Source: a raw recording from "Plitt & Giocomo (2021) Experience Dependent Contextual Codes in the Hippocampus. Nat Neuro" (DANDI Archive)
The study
Head-fixed mice run virtual linear tracks whose appearance is blended between two extremes (morph 0 and 1) while hippocampal CA1 is imaged, to study how prior experience shapes the representation of position and context. 'Rare morph' mice trained largely on the extremes; 'frequent morph' mice saw all blends equally often.

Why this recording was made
One of many sessions; nobody chose it for what it shows. Awake female frequent-morph mouse F5 (CaMKII-cre), two-photon imaging of the pyramidal cell layer; excitatory neurons express GCaMP6f (AAV1-CAG-FLEX), brighter as calcium rises. Left: fluorescence. Right: same field, rise above each pixel's clip median divided by local noise; active cells are bright spots, fine speckle is noise. Laps: 63 (morph 0.25) 2.8-23.7 s; 64 (0.5) 25.5-41.3 s; 65 (0.25) from 43.2 s. Rewards 16.4 and 34.7 s; licking 10.3-19.2 and 33.8-38.5 s; almost stationary about 16-18 and 34-38 s. 140 frames, about 0.32 s apart, 0-44.95 s; scale not recorded. Five raw frames averaged per frame, pixels binned 2x2, rigidly aligned, smoothed over neighbouring frames: brief events are blurred, and steadily bright cells vanish on the right.
Question: which cells brighten, when, and does this relate to position, running, reward or track?

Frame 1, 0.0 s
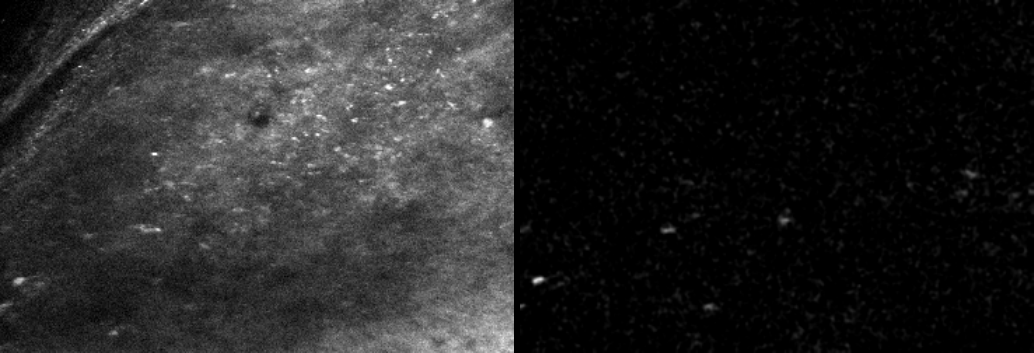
CA1 pyramidal neurons, the hippocampus's main output cells, are being read out through GCaMP6f, which brightens when spikes, especially bursts, let calcium into the soma. Each cell combines entorhinal and CA3 input under local inhibition. In other work, many CA1 cells fire only in a restricted part of a track (place cells), and some change their firing or "remap" when the context changes. Here the mouse will run a 0.25 morph, a 0.5 morph and then 0.25 again, so a cell tied to position should return on successive laps, whereas one tied to reward or stopping should follow those events. With so few laps, any match will be only suggestive.

At this moment, before lap 63 begins, the population is sparsely active. Only about half a dozen cells or small groups stand above their own baselines: one strongly, at the edge of the field away from the dense cluster of bright somata, and the others weakly, including a faint pair beyond that cluster. Most of the clustered somata are bright in raw fluorescence yet absent from the activity map, so their brightness is steady, probably from high GCaMP expression or resting calcium rather than new firing. The active cells are scattered, as expected in CA1, where neighbours often have unrelated fields. The strong cell may already be decaying from earlier spikes.

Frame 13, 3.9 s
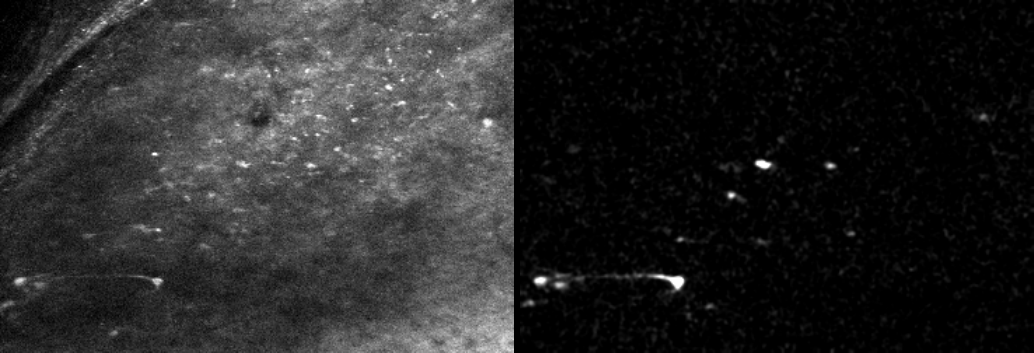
Around the start of lap 63, activity passes from cells at the field edge to a new set. The strong edge cell from 0.0 s fades, supporting the idea that it was decaying. Its neighbour then rises from about 1.3 s, before the lap, stays bright through 3.2 s and dims by 3.9 s, as the first edge cell brightens again.

At about 2.6-3.2 s another neuron lights up along with a long, tapering process reaching back toward the edge pair. This is probably a dendrite lying in the imaging plane, loaded with calcium by a burst whose spikes back-propagate, perhaps with a dendritic plateau. Soma and process brighten too close together here to tell where the calcium rise began.

By 3.9 s three separate cells near the dense cluster have switched on, two strongly. These could be early-track place cells, but the start of the lap or running would explain them equally well; the same point in lap 64 will be the first test.

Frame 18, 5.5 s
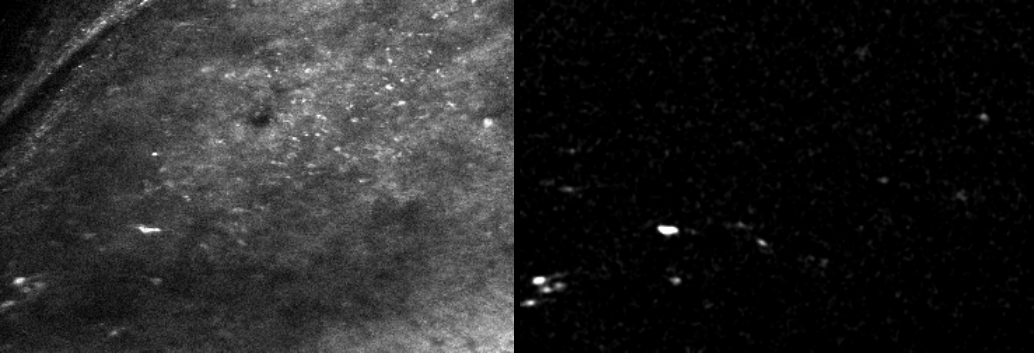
Early in lap 63, activity moves on to new cells, as expected if successive neurons are tuned to successive stretches of track, though time since lap start would give the same order. The cells near the dense cluster fade first, the strongest nearly gone by 5.2 s. A distant cell on the opposite side of the field rises by 4.2 s and is fading by 5.5 s, while an elongated neuron climbs from about 4.5 s and is among the brightest by 5.5 s. Such brief transients suggest short bursts, with GCaMP6f's decay stretching each one.

The neuron with the long process is recovering: its process dims before the soma and is lost by about 5.2 s. Relative to their own peaks, the far part of the process is close to baseline at 4.5 s while the soma still holds about half its rise. A thin dendrite probably clears calcium faster because of its high surface-to-volume ratio, though later spikes that failed to invade it would leave the same difference.

The edge group behaves differently. The first cell stays bright and the second dims to less than half its peak by 4.9 s, while a third edge cell switches on at 3.9-4.2 s and is only starting to fade at 5.5 s. The first cell's firing, spanning the lap start, is likelier repeated or prolonged than one narrow place field; the third, starting about 1 s into the lap, could have an early-track field.

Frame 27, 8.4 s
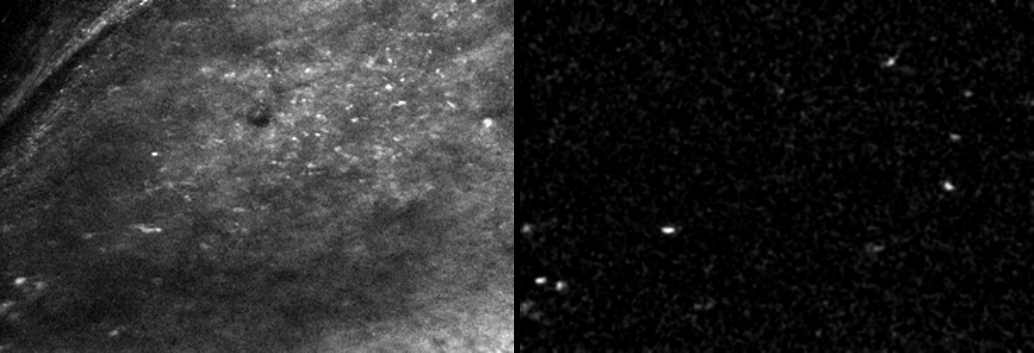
As lap 63 continues, activity passes between two adjacent neurons on the side opposite the edge group. The first rises sharply at about 5.8 s, peaks near 6.5 s and is gone by 8.4 s; its neighbour appears around 7.1 s, overtakes it by 7.8 s and then dims. Both are distinct at 7.4 s, so this is unlikely to be one cell shifting in the image. They could have offset place fields, with different inputs despite their closeness. A third cell nearby rises alongside the second, and another further off is active by 8.4 s. All this precedes licking and reward, so reward consumption cannot explain it, though position, running and elapsed time remain confounded.

The elongated neuron dims slowly over nearly 3 s, longer than GCaMP6f usually takes after a brief burst, so my short-burst reading probably does not fit this cell; it likely kept firing for a while. In the edge group, one member fades as another strengthens by 6.5 s, so these cells do not fire as one unit.

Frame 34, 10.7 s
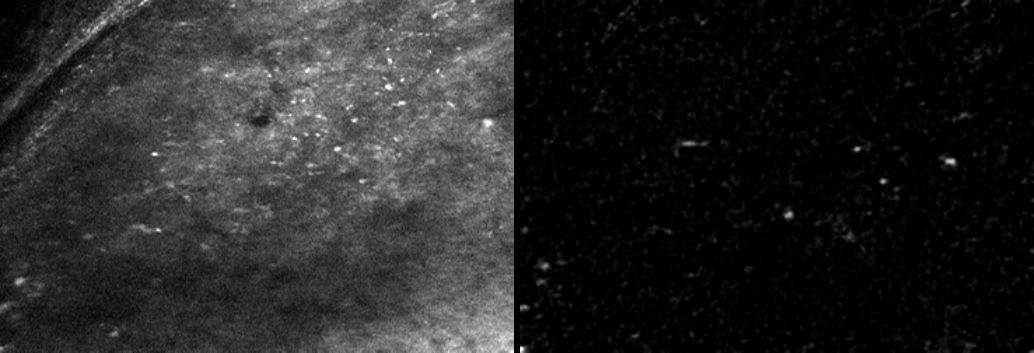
Late in the run toward reward, the population turns over quickly. The edge group, active since before the lap, dims by 9.7 s, as does a bright neuron between it and the dense cluster. On the opposite side, a soma that had already fired at 3.9 s fires again, more weakly, around 9.4 s, so a single narrow place field does not describe it. Another cell is bright at 9.7 s and almost gone by 10.3 s, and its close neighbour, only weak at 9.7 s, peaks at 10.0-10.3 s. Falls this fast suggest short bursts. Staggered place fields would produce this order, though elapsed time still would too.

Licking begins at 10.3 s, about 6 s before reward, so it is probably anticipatory. The neighbour and another cell still strengthening at 10.7 s were already active before it, so licking did not start them. Two others become clear around its onset and could reflect anticipation or position; lap 64 can test this. A thin streak at 10.7 s may be a dendrite, but tissue edges appear too, so movement is possible.

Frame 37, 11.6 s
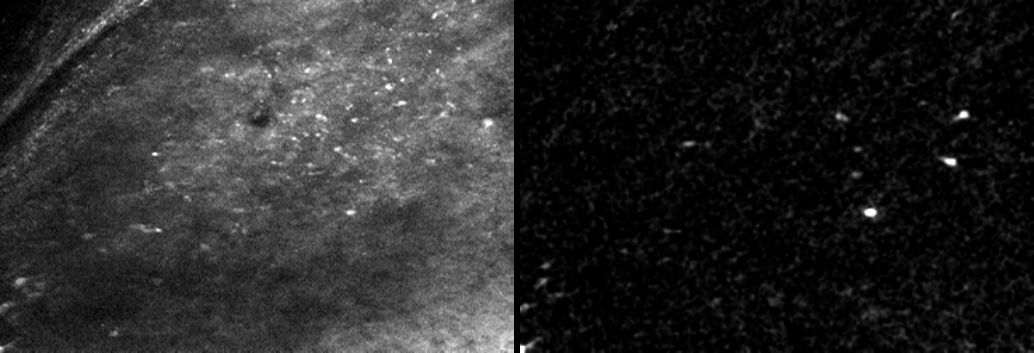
The active set keeps changing while the mouse is in its pre-reward licking period, so licking alone does not hold one fixed group of cells on. One neuron below the dense cluster is not distinct at 10.7 s, appears at 11.0 s and is the strongest by 11.3-11.6 s, when its soma also stands out in raw fluorescence. Such a steep rise suggests a burst. Two cells on the far side from the edge group also strengthen; both were already weakly active by 10.0 s, before licking, so licking did not recruit them. Both have a short tail, probably a proximal dendrite. Meanwhile another neuron peaks at 11.0 s and is almost gone by 11.6 s.

Staggered place fields approaching reward would explain this, but so would elapsed time or changing anticipation.

The thin streak peaks at 11.0-11.3 s and fades by 11.6 s while background speckle is still rising. Movement is now a less likely cause than a transient in a dendrite or an elongated soma.

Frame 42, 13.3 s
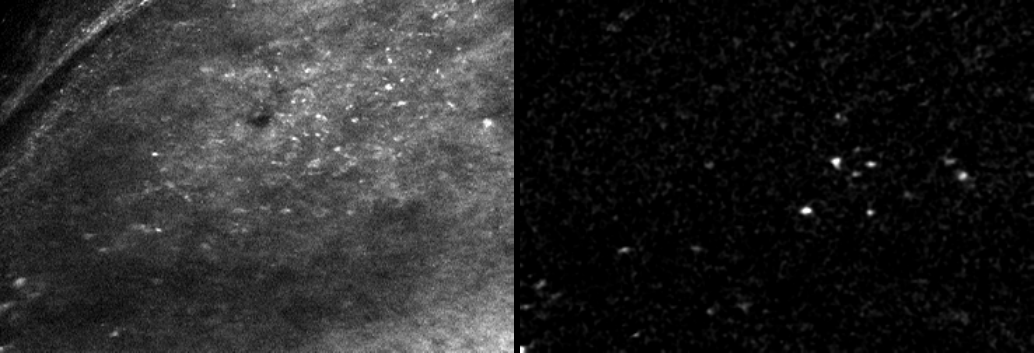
About 3 s before reward, with the mouse still licking and not yet stopped, CA1 hands activity to another set of cells. The two tailed neurons now separate: one is nearly gone by 12.3 s, while the other stays strong through 12.6 s and is weak by 13.3 s. The second probably fired for longer, so a common drive from licking does not fully explain their earlier joint rise. The neuron below the dense cluster fades gradually over about 1.5 s, consistent with calcium clearance after its burst, perhaps prolonged by a few further spikes.

As these decline, a cell beside the second tailed neuron rises from 12.6 s. Another below the cluster, barely visible at 12.6 s, is strong by 12.9 s, and one within the cluster jumps by 13.3 s; such steep onsets suggest bursts. All three start more than 2 s after licking began, so lick onset is an unlikely trigger. Successive place fields fit, but nearing reward or slowing could also recruit them.

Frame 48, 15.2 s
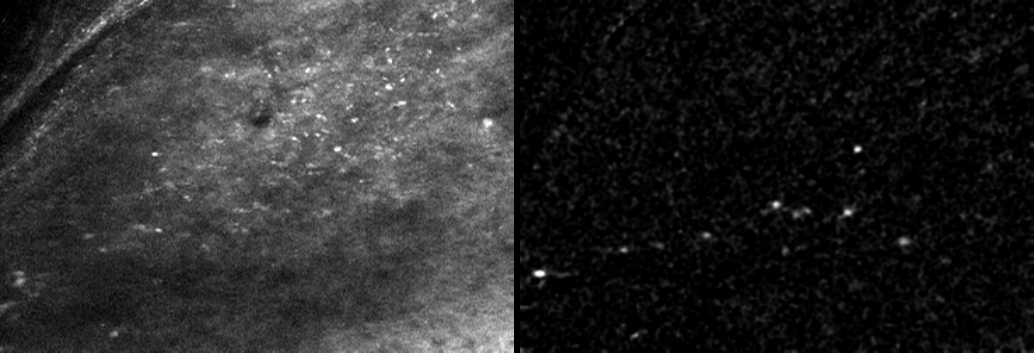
About 1-3 s before reward, CA1 moves through two more active sets while the mouse keeps licking. The neuron within the cluster and the one beside the tailed pair peak by about 13.9 s and are nearly gone by 14.9 s, probably after short bursts. A new neuron below the cluster rises from faint at 13.6 s to strong by 14.2 s, then fades. Its neighbour, already active, dims by 13.9 s, rebrightens at 14.2-14.6 s and falls again, so it probably fired a second burst, which passive calcium decay cannot explain.

At 15.2 s several scattered somata become distinct almost together, including one within the cluster, also brighter in raw fluorescence, and a strong one at the edge group. They precede reward delivery, so they could mark position, slowing or expectation. Background speckle also rises and a tissue edge faintly appears, so tissue movement may contribute; persistence as the mouse stops would favour firing.

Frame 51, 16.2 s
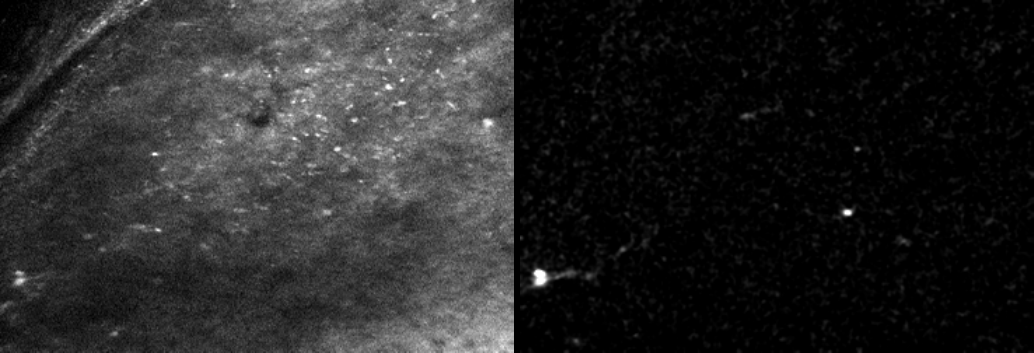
As the mouse slows to a near stop, still just before reward, CA1 activity contracts from several scattered neurons to a few strong ones. Two touching edge cells switch on in sequence: one is already bright at 15.2 s, and the other, the first edge cell of the lap's start, becomes strong by 15.8 s. Both stay bright at 16.2 s and stand out in raw fluorescence, favouring real firing over tissue movement. A process beside them lights up farther along its length, probably because calcium from repeated bursts has spread or accumulated in a dendrite, though which cell owns it is unclear. The neuron below the cluster peaks around 15.5-15.8 s and persists, whereas the cell within the cluster fades after 15.5 s and the weaker ones mostly disappear.

These rises precede reward delivery, so position, slowing or expectation remain possible. The returning cell also fired while the mouse ran at the lap's start, so it is not simply a stop cell; its partner had been silent until now, so a link to slowing or to this part of the track is still open for it. The background speckle falls too, consistent with less movement or quieter neuropil.

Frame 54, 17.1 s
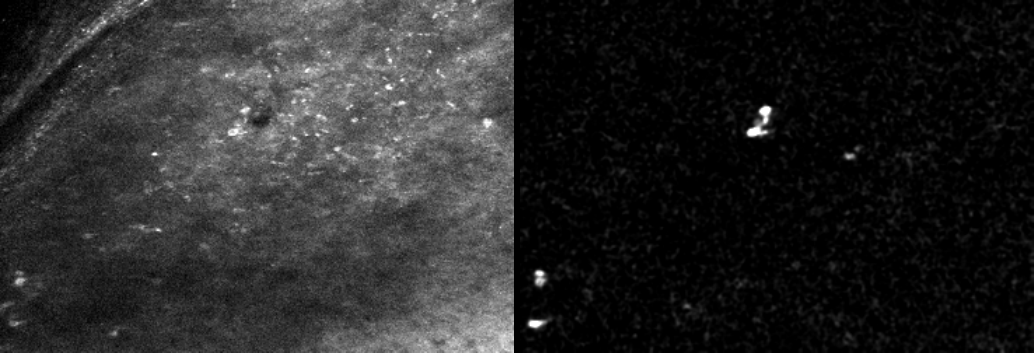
Around reward delivery (16.4 s), with the mouse almost stationary, CA1 recruits a tight new group at the margin of the dense cluster, beside a dark round gap that is probably a blood vessel. At least two neurons and a short link between them appear at 16.5 s, the upper one first, and are strong together by 16.8-17.1 s. The lower soma looks ring-shaped in raw fluorescence, as expected for cytoplasmic GCaMP around a darker nucleus, so real calcium entry is likelier than vessel movement. The link could be a dendrite or another cell.

The timing fits reward, but stopping, position or synchronous firing during a sharp-wave ripple, common at rest in other work, could also explain it; frame smoothing prevents exact ordering against reward. The 34.7 s reward will be a test.

Meanwhile the neuron below the cluster fades by 16.8 s, and the edge pair dims as its process disappears. A third edge cell switches on at 16.8 s and strengthens, so stopping does not hold one fixed set active.

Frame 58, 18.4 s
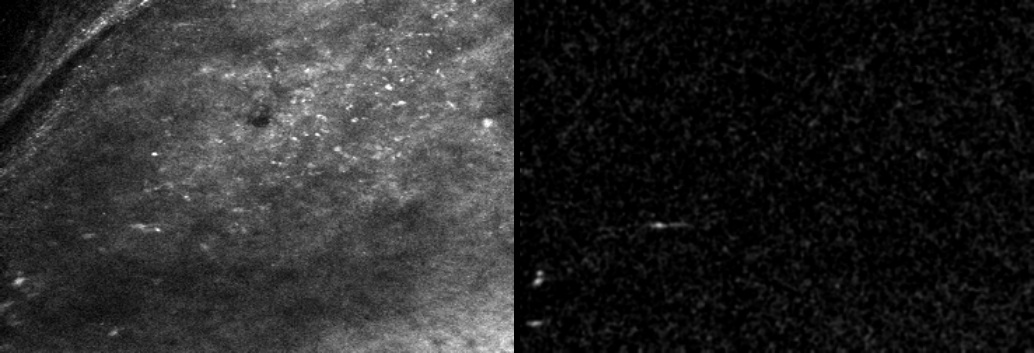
The neurons beside the probable vessel fall quiet while the mouse is still licking, so neither continued licking nor remaining stopped keeps them firing. Both dim together from 17.5 s, are faint by 17.8 s and have practically vanished by 18.1 s, with the link between them fading earlier. Their shared rise and fall fit one brief synchronous burst followed by calcium clearance; a reward-timed input or a ripple remains possible, as does one cell with its dendrite. A weak cell on the other side of the cluster also disappears.

The edge group dims more slowly and remains visible at 18.4 s, probably because some firing continued through the stop.

As the stop ends, an elongated soma or process emerges at 18.1 s and strengthens by 18.4 s. Renewed running or the next position could recruit it, but it overlies a structure already bright in raw fluorescence and background speckle rises too, so slight tissue movement could contribute.

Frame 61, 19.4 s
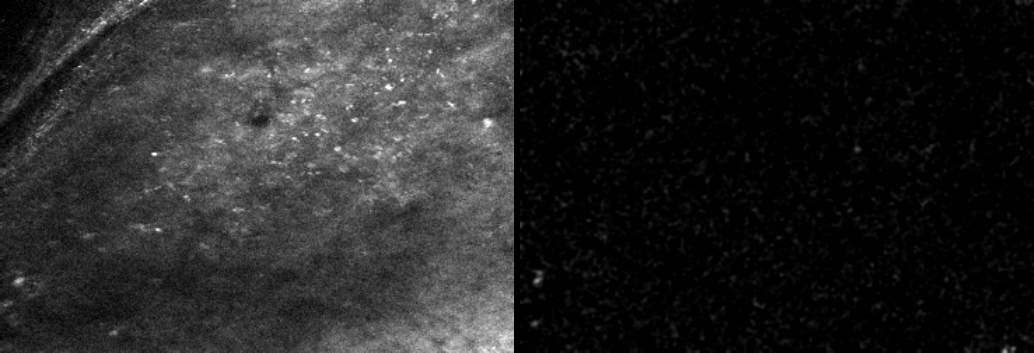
CA1 enters its quietest phase so far as the mouse runs on from the reward site and licking ends at 19.2 s. The edge neurons keep dimming: the third is almost gone by 19.4 s and the pair is only faintly visible. This slow loss probably reflects calcium clearance as their firing tapers off, so they do not simply follow either stopping or running. With few cells replacing them, this part of the track may be sparsely represented among the imaged cells, although a brief lull after reward would look the same.

The elongated structure stays strong at 18.8 s, then is barely visible at 19.1 s and gone by 19.4 s. A drop that abrupt is fast for GCaMP6f decay and coincides with weaker background speckle, making slight tissue movement as running resumed a likelier cause, though a brief dendritic transient remains possible.

At the opposite corner, a small signal appears by 19.1 s and strengthens by 19.4 s, perhaps the next neuron to be recruited.

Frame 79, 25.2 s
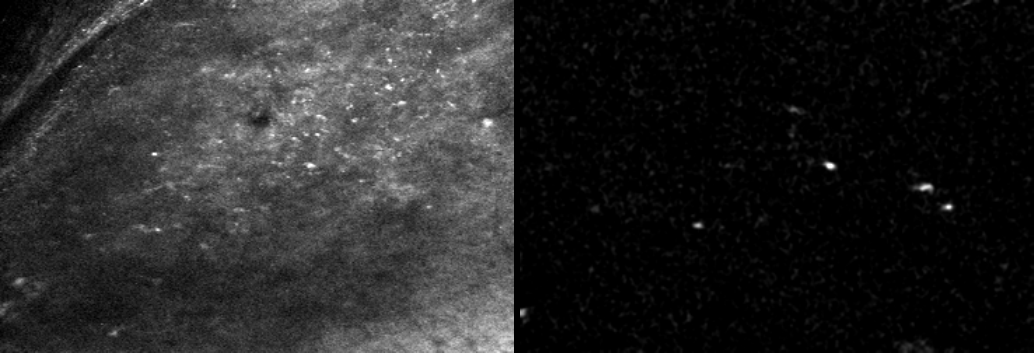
CA1's post-reward lull ends quickly: two new somata are active by 20.4 s and dark by 21.3 s, weakening my idea that this part of the track is sparsely represented. The small corner signal at 19.4 s did not grow into the next recruited cell. Three other neurons then come on. One peaks at 22.3 s and is gone by 23.6 s. Another switches on at 21.3 s, about 390 cm along the track, and stays bright until about 23.6 s, fading as the lap ends, which suggests prolonged firing. This is the cell that peaked at 10.0-10.3 s, so it is active at two or more places. Late-track fields or time since reward fit both.

A long, thin process with no clear soma lights up at 22.6-23.0 s and is fading by 23.3 s, probably a dendrite crossing the imaging plane. After lap 63 ends at 23.7 s, a neuron flares at 24.3 s with short branches, consistent with a burst invading its dendrites; by 25.2 s only its soma remains clear, beside a newly active cell. More somata join elsewhere, including the one that fired at 3.9 and 9.4 s, now the strongest. These could mark the lap transition, but the edge neurons strong before lap 63 stay quiet, so the two pre-lap periods recruit largely different cells.

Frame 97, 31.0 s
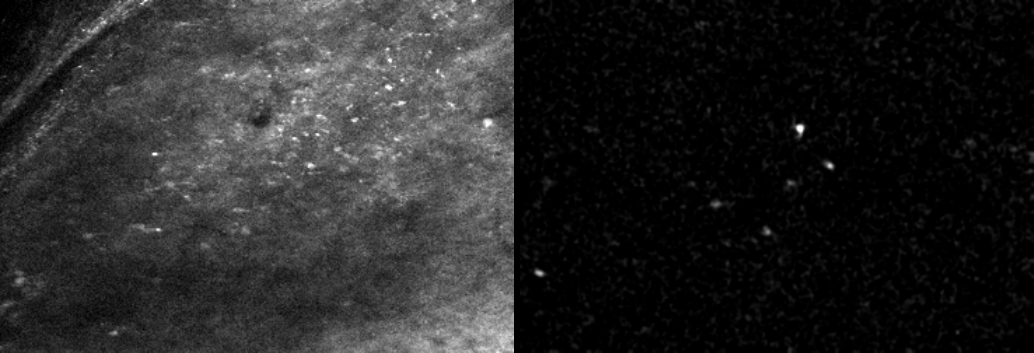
As lap 64 begins, CA1 drops most of its pre-lap ensemble: three somata bright at 25.2 s are faint or dimming by 26.2 s. An elongated neuron away from the cluster takes over at 26.2-27.2 s and fades over about two seconds, suggesting prolonged firing or slow calcium clearance. As it fades, its touching neighbour, the elongated neuron that was so strong early in lap 63, brightens weakly and peaks at 28.5 s. It does so about 165 cm along the track, within the stretch where it peaked before (about 155-195 cm), though at about a third of the earlier signal. Another cell peaks at 27.5 s and is almost gone by 29.1 s.

The population is nearly silent at 29.1 s, then new cells join, including one that is faint at 30.1 s and the strongest by 30.4-31.0 s. One pre-lap neuron, already seen twice in lap 63, rebrightens from 30.4 s, so neither a single narrow place field nor a pure lap-transition role explains it.

Two edge cells brighten at about 26.5 s. One is the third edge cell of lap 63, again active in the first part of the track but about half as bright; the other is new. The two edge cells that dominated before lap 63 stay silent. So a few cells recur near matching positions with weaker signals, as a change in firing rate between the 0.25 and 0.5 morphs would give, but lap-to-lap variability or different running speed would do the same. Most of lap 63's early cells do not clearly return.

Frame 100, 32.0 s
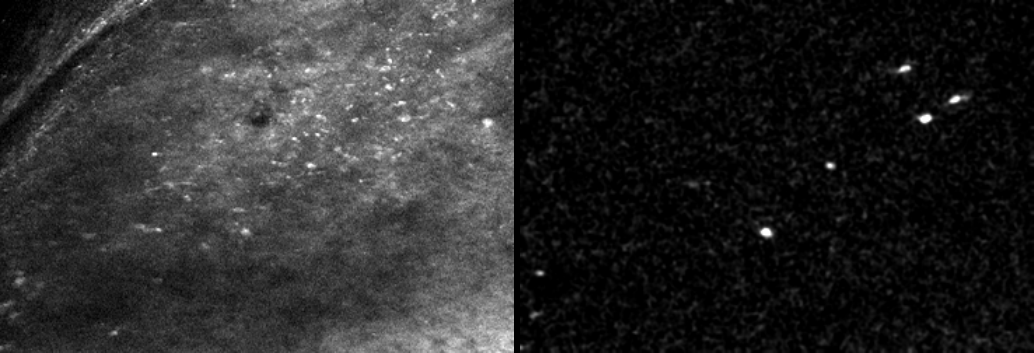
About 3 s before reward in lap 64, CA1 switches to a new ensemble before any licking. The neuron near the probable vessel dims by 31.4 s and is gone by 31.7 s, probably after a short burst. A neuron below the dense cluster jumps from faint to strong by 31.4 s and also brightens in raw fluorescence. Two cells on the side opposite the edge group emerge at 31.4 s and strengthen by 31.7 s, the lower one still climbing at 32.0 s, when a third nearby cell joins. Another soma, the one that was strong just before the lap, stays on throughout, so firing or slow clearance there outlasts the handover.

The arrangement resembles 11.0-11.6 s of lap 63, when a cell below the cluster and the tailed pair brightened, but these are different neurons: none of the new somata lies where those three did, and the tailed pair and the earlier cell below the cluster stay quiet. At about 270-290 cm, slightly short of where that earlier set fired, CA1 is therefore using largely different cells. A changed context could cause this, as could unreliable firing from lap to lap. Since the new set precedes licking, licking is not required to recruit it.

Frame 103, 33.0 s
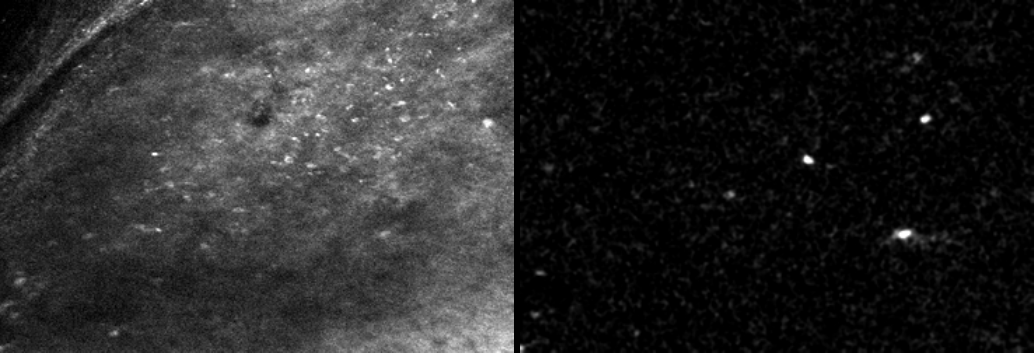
As the mouse nears reward in lap 64, still before licking, CA1 hands activity to new neurons. The cell below the dense cluster dims by 32.3 s and is gone by 32.7-33.0 s, suggesting its firing ended abruptly. Of the three cells opposite the edge group, two fade by 33.0 s while the lowest stays strong, so they do not share one firing window. A neuron in the cluster rises from 32.7 s to strong at 33.0 s. It is not the cluster cell that fired before reward in lap 63; it had instead fired briefly at 20.4 s, after that reward and farther along the track, so its two bouts match neither position nor reward. A cell active at 3.9 s, early in lap 63, also fires briefly here near 32.7 s, another sign that one place field per cell is too simple a description.

Another neuron, in a sparsely labelled area, appears faintly with its branches at 32.3 s, brightens by 32.7 s and also emerges in raw fluorescence. Its branches peak at 32.7 s and dim by 33.0 s while the soma is still at its peak. This fits a burst loading soma and dendrites, with calcium clearing faster from the thin branches, although their weaker signal may simply reach noise sooner.

